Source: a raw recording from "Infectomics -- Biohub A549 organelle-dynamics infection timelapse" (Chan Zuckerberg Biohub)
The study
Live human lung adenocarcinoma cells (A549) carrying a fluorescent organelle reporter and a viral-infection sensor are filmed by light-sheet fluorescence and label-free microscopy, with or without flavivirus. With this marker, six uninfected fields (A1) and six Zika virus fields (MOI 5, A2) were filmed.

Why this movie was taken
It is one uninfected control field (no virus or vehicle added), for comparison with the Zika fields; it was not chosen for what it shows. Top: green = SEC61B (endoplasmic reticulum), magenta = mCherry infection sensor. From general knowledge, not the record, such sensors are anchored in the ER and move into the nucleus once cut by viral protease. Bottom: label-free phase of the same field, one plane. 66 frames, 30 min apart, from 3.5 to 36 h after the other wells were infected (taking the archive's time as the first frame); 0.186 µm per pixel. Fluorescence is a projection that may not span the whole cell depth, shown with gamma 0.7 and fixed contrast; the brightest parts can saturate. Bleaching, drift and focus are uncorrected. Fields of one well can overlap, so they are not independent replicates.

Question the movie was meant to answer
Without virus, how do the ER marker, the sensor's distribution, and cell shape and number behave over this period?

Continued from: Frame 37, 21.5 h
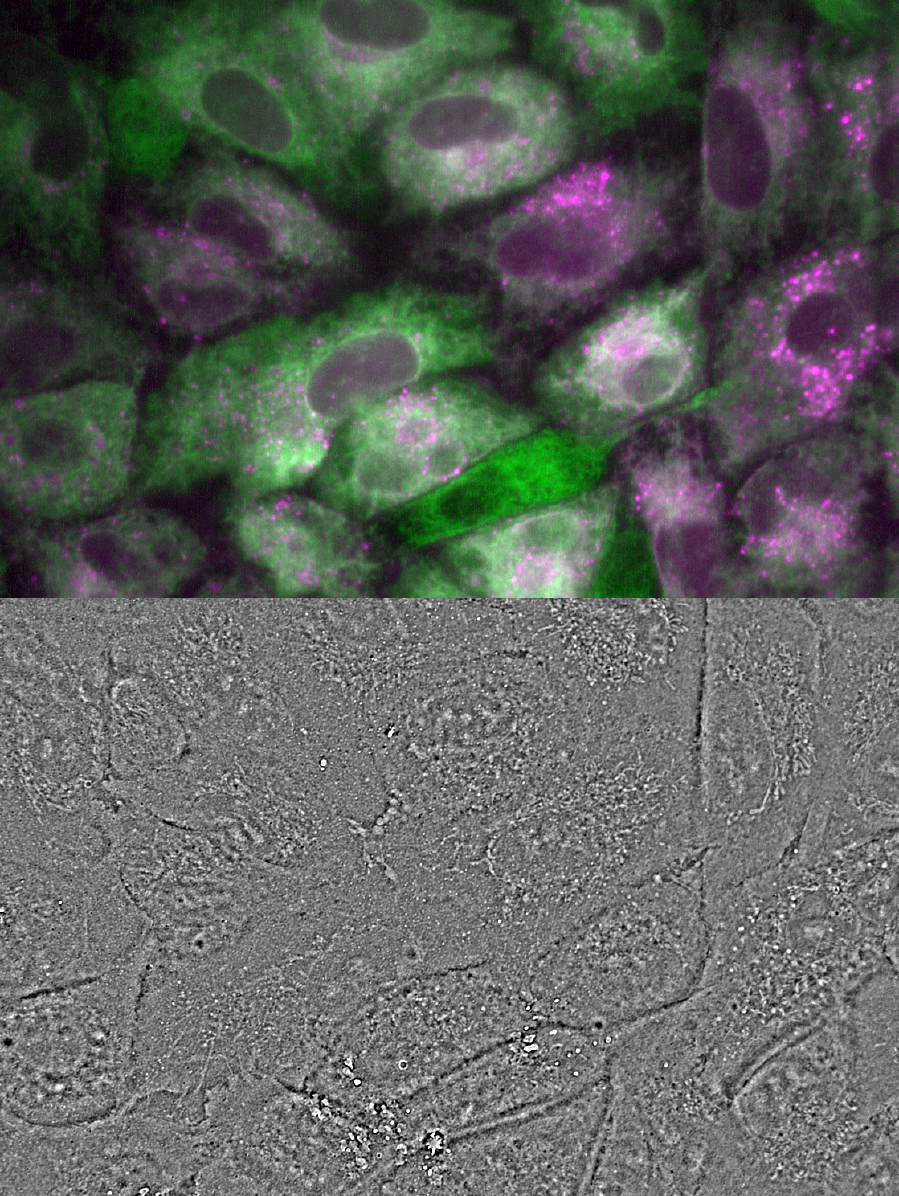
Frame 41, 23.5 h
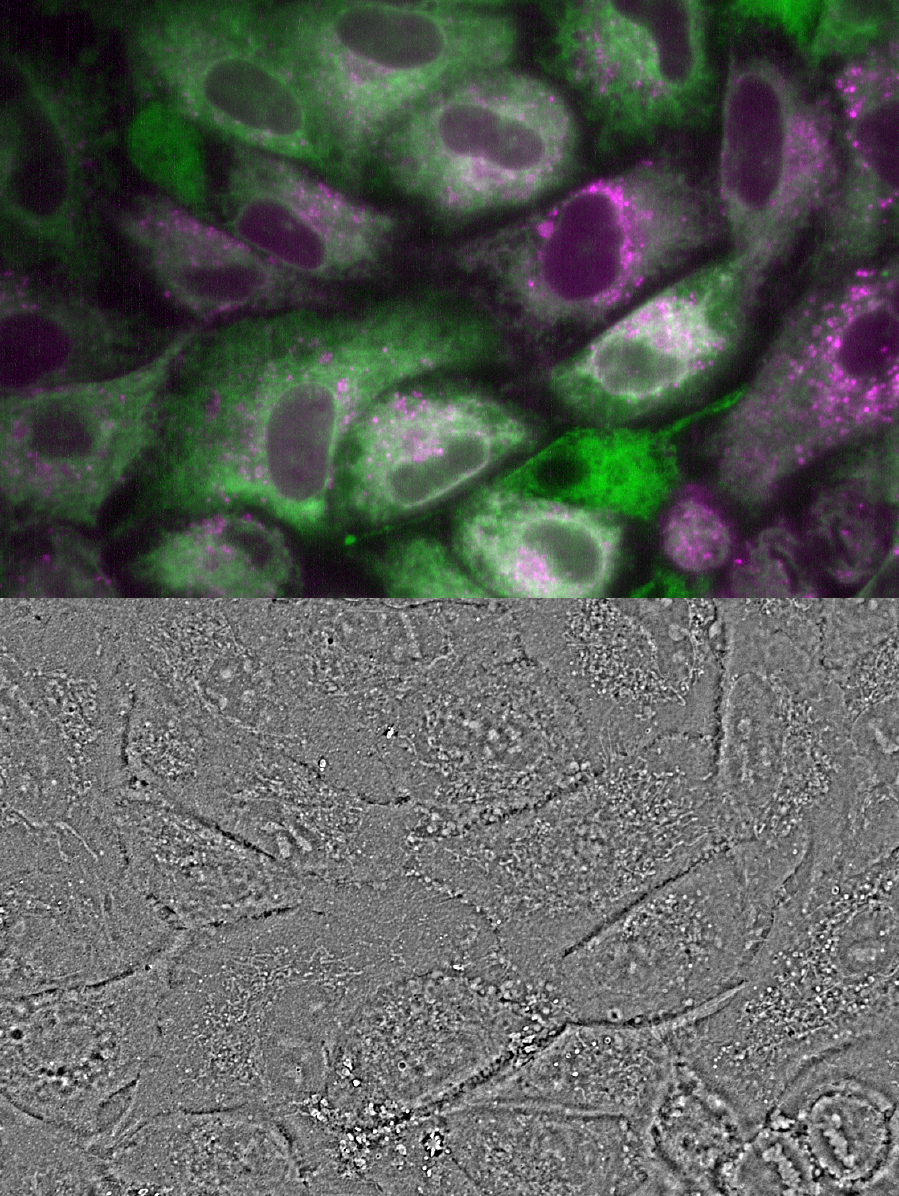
Two neighbouring cells at the lower right very probably enter mitosis, the first convincing rounding since the upper-right pair. Both are spread at 22.5 h. By 23.0 h the left one has lost its nuclear outline and its margins are drawing in, and by 23.5 h three thick-edged bodies occupy the area, so at least one cell has probably divided, though I cannot assign each body to its mother. The right-hand bodies have swirled or layered ER and bar-like centres in phase, perhaps condensed chromosomes. Respreading must confirm survival.

The SEC61B-rich cell beside them reverses its advance: its lower-left end thins to a beaded tail from 23.0 h as its body broadens toward the space being vacated.

The puncta-rich cell's nucleus turns from lying across the cell to upright, consistent with nuclear rotation, and its puncta change from a cap to a ring. A ring preceded the large central cell's mitosis, so division may follow. Its nucleus looks more sensor-rich mainly because overlying ER signal thins; sensor is not clearly gained.

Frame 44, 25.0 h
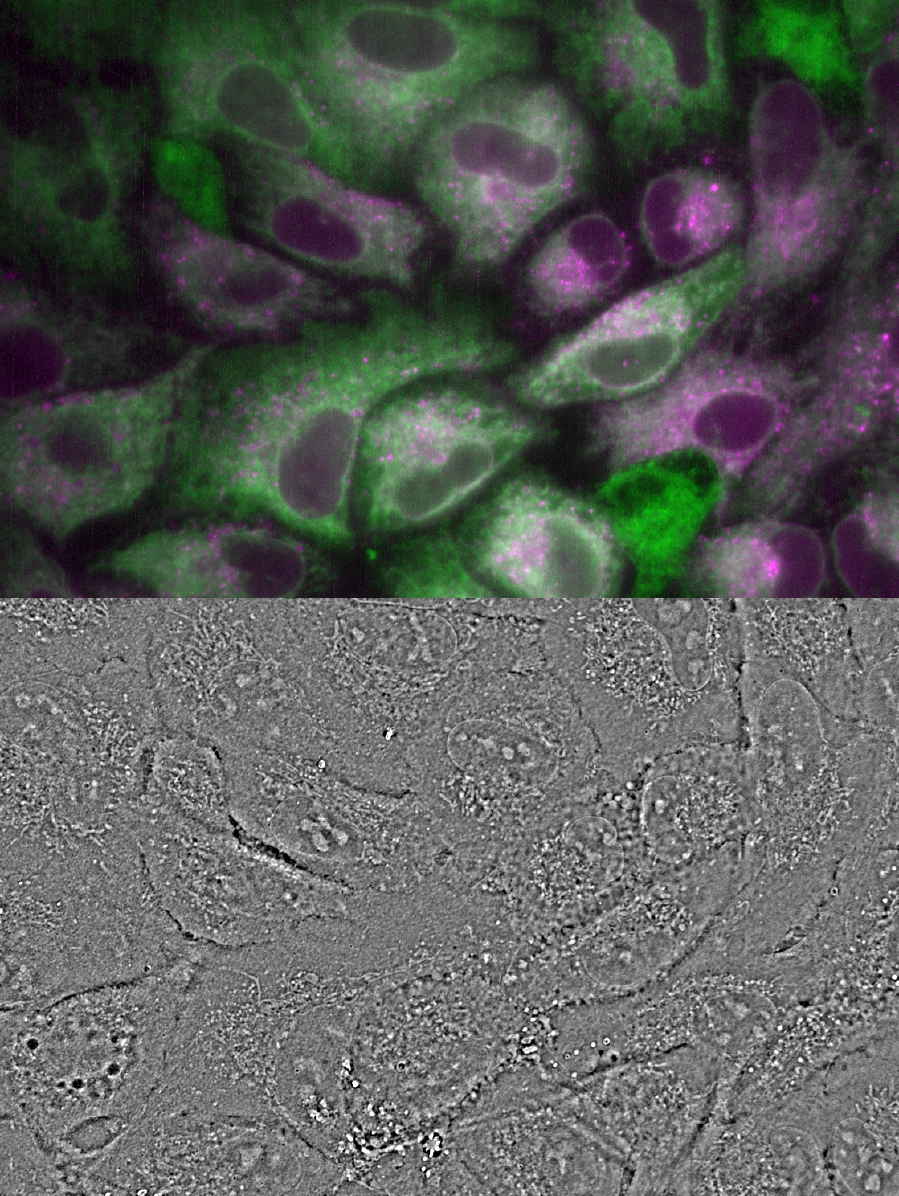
The puncta-rich cell divides, as its 23.5 h ring of sensor puncta hinted. By 24.0 h it has rounded into a thick-edged teardrop, its dim centre lacking an envelope and its puncta surrounding it. By 24.5 h two daughters have blebbed edges and puncta gathered tightly beside the nuclei; by 25.0 h both show envelope rims but are still compact.

The lower-right rounded cells survive, confirming mitosis there. The left body extends upward by 24.0 h, fans out, and moves its nucleus about 20 µm into free space by 25.0 h. Two others flatten with clear nuclei; a fourth daughter, if present, is probably out of view.

The puncta-rich nucleus's weak sensor haze falls by more than half over the mitotic centre, while the surrounding cytoplasm changes much less, and returns to nearly its earlier level in the daughter nuclei. This suggests a small soluble pool, shut out by the spindle and chromosomes and then reimported, rather than sensor newly released by cleavage. Out-of-focus cytoplasm still contributes, because SEC61B signal dips at the mitotic centre too.

The SEC61B-rich cell drops its right-hand process by 24.0 h and contracts toward the newly opened space, leaving a small ER-containing remnant at its old tail.

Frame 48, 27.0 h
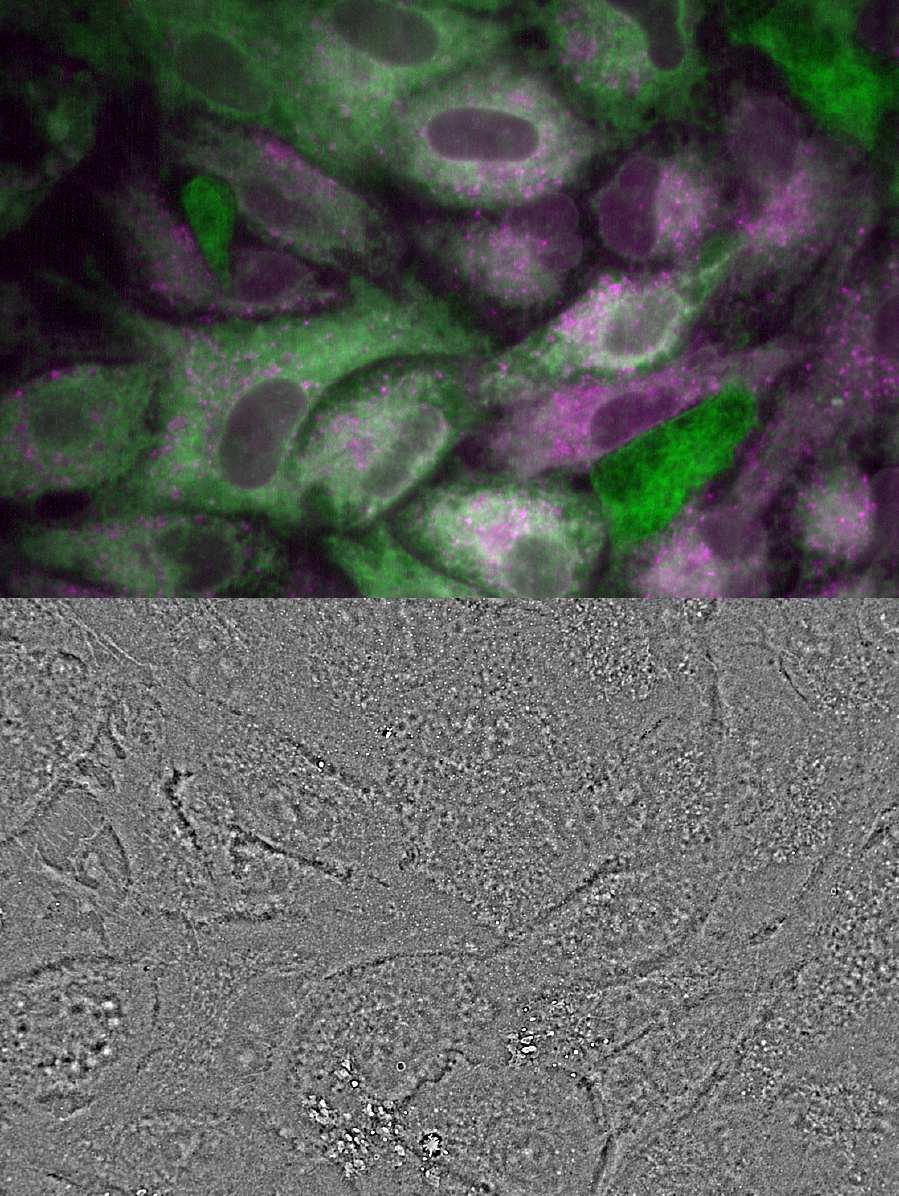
The puncta-rich cell's two daughters both survive and re-enter interphase, confirming that division. By 26.0 h their compact bodies are flattening and the sensor puncta begin to fan out from their tight juxtanuclear clusters, as expected when adhesions and microtubule tracks re-form. Their nuclei look larger and lobed, with haze persisting but not clearly increasing, so a small imported mCherry pool remains plausible.

Nearby, the spindle-shaped cell draws a lower-left process against its neighbour by 26.0 h, while the sensor-rich cell below advances leftward, closing the gap between them. That cell's nucleus elongates as the SEC61B-rich cell stretches alongside, probably through crowding or its own polarization. The upper central cell's two-lobed nucleus becomes smoothly oblong by 27.0 h, another reversible or viewing-dependent lobing.

At the far left, a cell withdraws, leaving a sparse area with fine strands, probably retraction fibres. The small SEC61B-rich cell wedges downward between neighbours. I see no convincing new division or death; fluorescence at 25.5 h is too defocused to judge.

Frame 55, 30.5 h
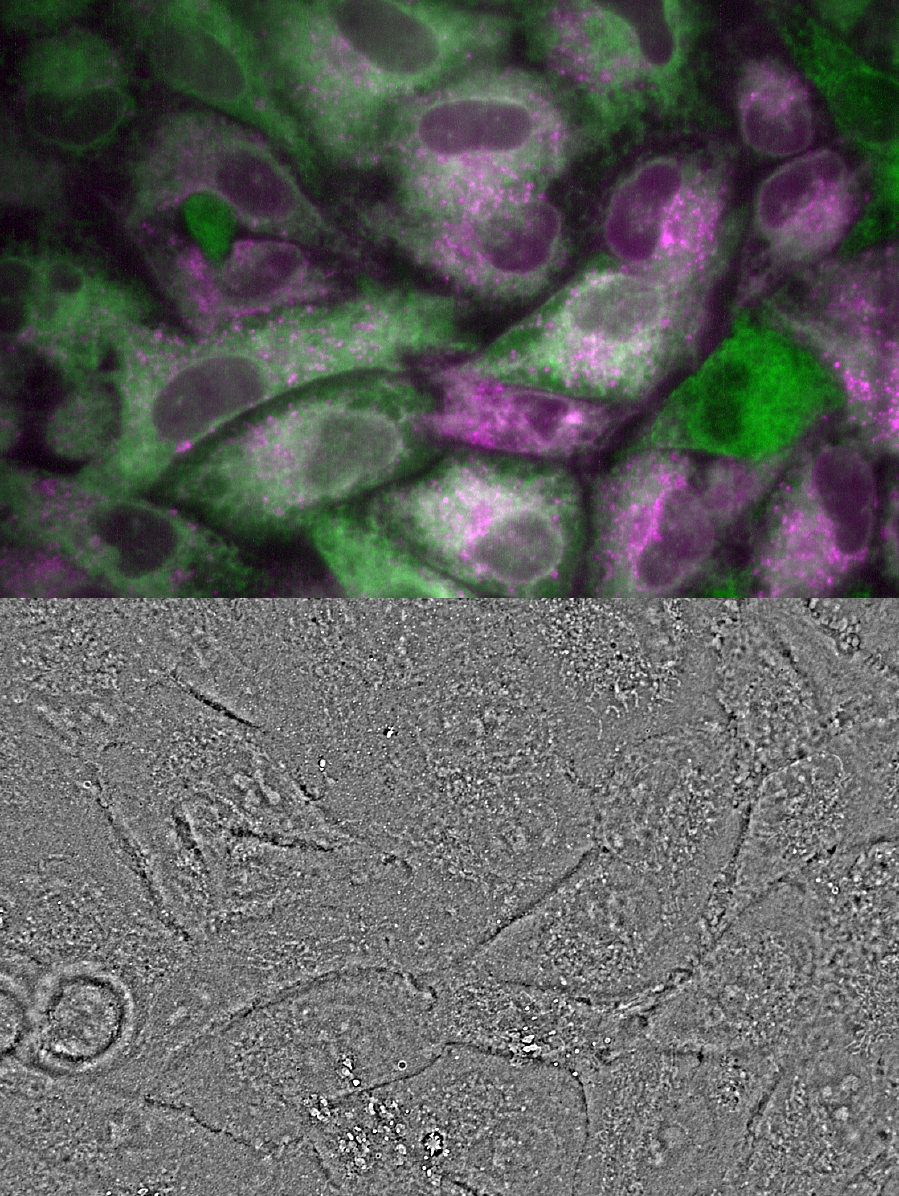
Division resumes: one cell completes mitosis and a second is very probably dividing. The sensor-bearing cell at the upper right is flat at 28.5 h and a thick-edged teardrop by 29.5 h, with sensor puncta beside a dark patch that is probably the chromosomes. Two daughters replace it by 30.0 h and show envelope rims while flattening by 30.5 h. Sensor haze falls by about half over the dark patch and returns in the daughter nuclei, again suggesting that a small soluble pool is reimported.

The heavily vacuolated cell at the left edge rounds by 30.0 h, and two round bodies lie there by 30.5 h. If they respread, such vacuoles do not prevent division.

The larger SEC61B-rich cell broadens from a spindle into a triangle and moves about 20 µm up and right. Its sensor-rich neighbour loses its right process by 29.5 h and compacts, its sensor condensing into a dense focus beside a narrowed nucleus. Crowding is likely, though early stress is possible; its nucleus stays weaker in sensor than the cytoplasm around it. The large left-central nucleus rotates toward horizontal as its neighbour wedges leftward.

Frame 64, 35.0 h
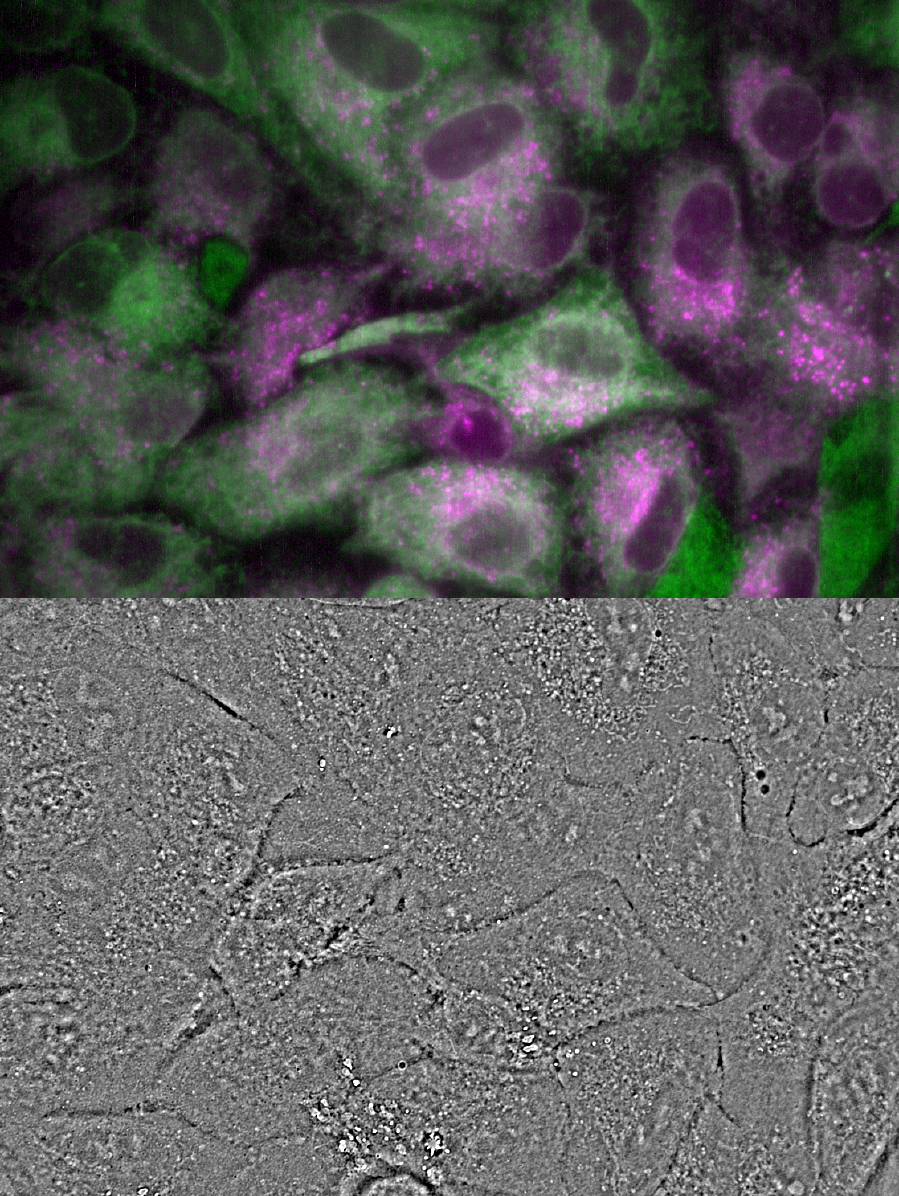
The sensor-rich cell crowded between its neighbours keeps shrinking, losing roughly a third of its visible area, yet its sensor remains mainly in the cytoplasm. Its nucleus looks increasingly filled from 33.5 h because the SEC61B signal over it drops to almost nothing by 34.5 h, leaving a weak sensor haze exposed beside a persisting bright focus. The haze itself does not rise: it is about as strong at 33.5 h as at 30.5 h, declines slightly by 35.0 h, and stays below the sensor signal of the surrounding cytoplasm. Thinning of the ER-containing cytoplasm above the nucleus, probably as crowding reshapes the cell, explains this without sensor cleavage or a leaky envelope. Phase shows no fragmentation, so there is no sign of death, and a nucleus that merely looks sensor-rich is not evidence of virus.

The larger SEC61B-rich cell retracts a beaded rear edge by 32.0 h and crawls about 20 µm to the right edge, while another SEC61B-rich cell enters from the bottom edge. The triangular cell and a small sensor-bearing cell spread into the space. At left, a puncta-bearing daughter wedges downward, while the large cell's ER-filled extension narrows to a sliver.

The upper-right daughters survive with intact nuclei. The left-edge round body flattens, supporting division of the vacuolated cell. An ER-rich cell at the bottom edge, still spread at 34.5 h, withdraws and rounds by 35.0 h, perhaps in mitosis.

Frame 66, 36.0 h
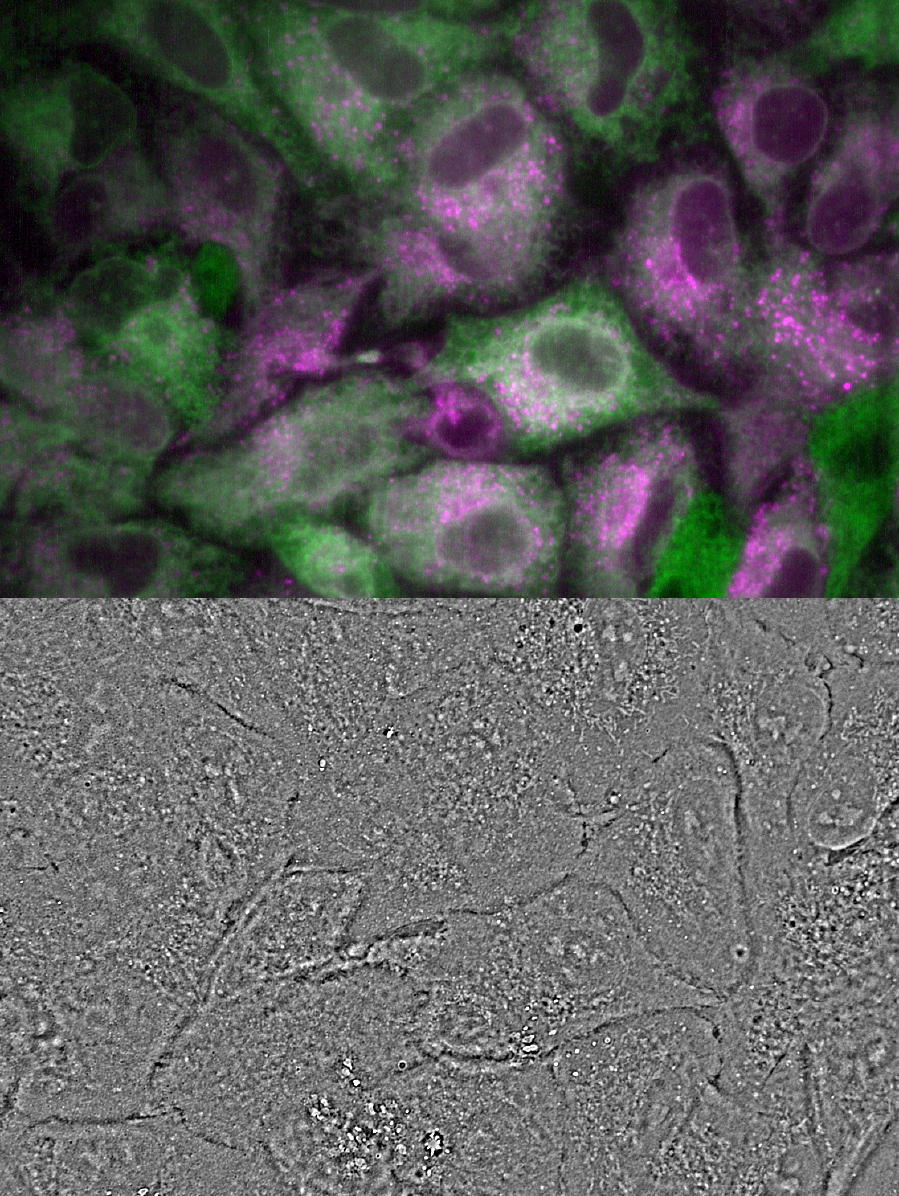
The crowded sensor-rich cell keeps its sensor outside the nucleus. By 36.0 h its nucleus is plainly darker than the surrounding ring, its weak haze having fallen by about a quarter since 35.0 h, and the juxtanuclear focus has opened into clustered puncta as the cell rounds out. A small soluble nuclear pool, with some signal from cytoplasm above and below, fits this; nuclear export or focus could account for the fall. I see no sign of death.

Beside it, the SEC61B-rich sliver shortens steadily to a speck, probably a process being withdrawn, while the triangular cell's edge extends along that boundary. At the bottom edge, an ER-rich cell is spread again by 35.5 h where the round cell stood, and by 36.0 h reaches further into the gap. Rounding and respreading within about an hour match the mitoses here, but only one cell is seen to return, so division there remains unproven. The small round lobe beside an upper-right daughter nucleus disappears as that nucleus becomes one long oval, through rejoining or rotation.

Over this movie, uninfected cells migrate, divide, change ER shape and indent their nuclei, yet sensor stays mainly in cytoplasmic puncta. Only nuclear sensor that clearly exceeds the cytoplasm would convincingly suggest infection.

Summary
Uninfected A549 cells behave as a motile, proliferating epithelial sheet. They crawl by extending one end and releasing the other, and the SEC61B-marked ER follows each shape change. At 3.5 h broad substrate is open; migration closes much of it by 9.0 h, mitotic rounding reopens gaps around 13.0 to 15.5 h, and the sheet is nearly continuous from about 19.5 h. Around ten divisions, some only probable, run from 10.5 to 30.5 h. In each well-seen case the cell detaches and rounds, the envelope rim disappears and ER packs around a dim centre, as at 15.5 h. Daughters then respread along retraction fibres and regain envelope rims and ER network, usually within an hour or so. Sensor puncta, probably lysosomes, pass to both daughters, sometimes unequally, as at 16.5 h. They also cluster and disperse in interphase, consistent with microtubule transport. Nuclei indent, turn and round out. One crowded cell's nucleus looks filled with mCherry from 33.5 to 35.5 h, but its sensor stays below that of its cytoplasm; it stands out because the overlying ER signal disappears. No death was convincingly seen.

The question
The movie answers partly. Without virus, the ER stays a network around clear nuclear rims, with no lasting collapse or inclusion; dense layers are temporary and mitotic (15.5 h). The sensor stays mainly in cytoplasmic puncta, with a weak haze in many nuclei (3.5, 9.0, 23.5 and 36.0 h) that is usually weaker than the cytoplasm and never clearly stronger. By contrast, most of the clearly filled nuclei in one Zika field between 23 and 30.5 h exceed their surroundings roughly three- to sevenfold, so nucleus-to-cytoplasm ratio is a better test than apparent nuclear tint. Cells change shape constantly, and divisions and crowding indicate rising number, but edge crossings prevent an exact count. Field-average SEC61B falls by about 30% while sensor rises by about a third between 6.0 and 36.0 h. Bleaching cannot explain the sensor rise, but filling of open space, focus and true expression change cannot be separated. Both signals also step together at about 9.5, 18.5 and 23.5 h and blur at 25.5 h, in the Zika well as well, so those changes come from imaging. One field cannot show variation between cultures.

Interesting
1. Sensor puncta ring the intact nucleus before mitosis in the large central cell (15.0 h) and the puncta-rich cell (23.5 h). In the central cell they draw in gradually, from a median of about 9 µm from the nucleus at 8.0 h to 4.5 µm at 15.0 h. This could reflect inward lysosome transport before rounding, or partly the cell's narrowing. Confidence is moderate, from two cells. LysoTracker or LAMP1 with a DNA label would test identity and timing, and dynein inhibition the transport.

2. Nuclear haze falls by half or more over mitotic centres (24.0 and 29.5 h) and returns in daughter nuclei, which suggests some soluble mCherry is reimported. Out-of-focus cytoplasm is a strong alternative, because ER signal dips there too, so confidence is low to moderate. Optical sections with a nuclear marker, an uncleavable sensor and immunoblots for cleaved mCherry would discriminate.

3. Nuclear lobing appears and disappears within hours, as in the large central cell's lower daughter (two-lobed at 17.5 h, oval at 18.5 h). Microtubule pressure and crowding could deform a compliant envelope, but rotation could mimic this. Confidence in real reshaping is moderate to low. Three-dimensional lamin imaging with nocodazole or lamin A/C changes would test it.

